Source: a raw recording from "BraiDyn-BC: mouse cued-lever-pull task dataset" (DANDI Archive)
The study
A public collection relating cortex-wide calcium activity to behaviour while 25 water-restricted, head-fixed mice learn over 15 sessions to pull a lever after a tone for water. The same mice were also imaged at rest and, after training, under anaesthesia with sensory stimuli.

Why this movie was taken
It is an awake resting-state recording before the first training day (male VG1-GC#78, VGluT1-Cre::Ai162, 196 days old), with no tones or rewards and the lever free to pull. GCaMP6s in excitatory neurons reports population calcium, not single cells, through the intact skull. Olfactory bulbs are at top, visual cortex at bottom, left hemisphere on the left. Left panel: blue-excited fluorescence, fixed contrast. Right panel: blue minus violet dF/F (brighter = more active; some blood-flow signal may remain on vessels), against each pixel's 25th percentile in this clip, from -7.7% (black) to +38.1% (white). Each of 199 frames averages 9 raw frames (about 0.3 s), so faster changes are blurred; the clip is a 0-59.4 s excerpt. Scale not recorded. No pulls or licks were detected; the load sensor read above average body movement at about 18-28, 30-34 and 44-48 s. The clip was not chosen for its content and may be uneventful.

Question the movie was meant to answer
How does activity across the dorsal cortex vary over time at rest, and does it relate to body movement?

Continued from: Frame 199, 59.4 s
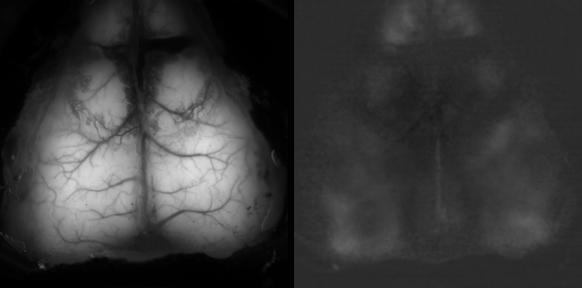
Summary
Excitatory neurons of the dorsal cortex move together through a small set of network states, probably set by thalamic input, corticocortical and callosal links, and arousal. GCaMP6s reports these as regional calcium, mostly mirrored across the hemispheres. Until about 17 s, without flagged movement, frontal-motor, lateral somatosensory, visual and probable retrosplenial areas rose and fell within a second or so, with deep troughs at 8.7 and 15.9 s. Around 18, 30 and 44 s, broad activation gave way to a split state: limb-trunk somatosensory and visual cortex rose to 20-38% while anterolateral frontal cortex stayed near reference and lateral areas rose little (21.3-27.6, 31.2-33.9 and 44.7-46.8 s). Body feedback probably sustained the limb domains. As each episode waned, anterolateral frontal bursts returned (28.2, 35.1 and 48.0-48.9 s). Resting-type alternation then resumed, with troughs at 50.1 and 53.7 s, a frontal-lateral burst at 51.0 s, and a movement-like pattern at 57.0 s, like that at 41.4 s. Olfactory bulbs often opposed cortex early but rose in movement-like states. The midline veins brightened during movement, probably as they lost blood, so levels near vessels are less certain; image shift was negligible.

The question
The movie answers in large part. Resting activity is structured, bilateral and changes within about 0.3-1 s. It also follows movement: all three flagged periods brought strong limb-trunk activation, and across the thirty 2-s sensor readings probable hindlimb activity tracked the load (r about 0.92). The relation continued below the sensor's average (rank correlation about 0.7), so the limb patterns at 1.2-2.4 and 41.4 s, when the sensor was near average, may reflect small movements. The one at 57.0 s had no sensor increase. Anterolateral frontal cortex did the opposite, exceeding 7% in 46% of unflagged frames but 3% of flagged ones. Much remains unrelated to flagged movement, including the frontal bursts and troughs. Three episodes in one mouse cannot establish cause, and averaging, slow GCaMP6s and unmeasured facial movement prevent separating preparation, arousal and feedback.

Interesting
1. Anterolateral frontal bursts stopped during movement and returned as each episode waned. Because a burst falls within any 0.9 s of rest about 70% of the time, this is better read as resting dynamics resuming than as a special offset signal, although secondary motor cortex rises when other mice stop walking spontaneously (PMC10120783). Orofacial movement is an alternative. So, less likely, are the brief, symmetric anterolateral discharges reported in some other GCaMP6 lines (PMC5604087), which 0.3 s frames cannot exclude. Face video with fast field-potential recording over many offsets would test these.

2. The probable forelimb focus was right-biased (17.4, 31.2 and 44.7 s), but the left led at 33.3-34.2 and 41.4 s. The right focus also dominated when this mouse pulled a lever with its right forelimb in a later session, so the bias may be a lasting feature of this mouse (left-paw bracing, or uneven labelling or optics), with the reversals reflecting paw use. Confidence in a neural origin is moderate. Paw tracking, forepaw stimulation maps and local nerve block would test it.

3. Visual cortex could stay low on one side only (right at 17.4 s, left deepest at 56.1 s), so shared arousal cannot be the whole explanation. Local inhibition or unequal visual input might contribute; confidence is low to moderate, given possible blood signal. Recording in darkness with eye tracking, plus calcium-insensitive GFP controls and interneuron imaging, would separate these.

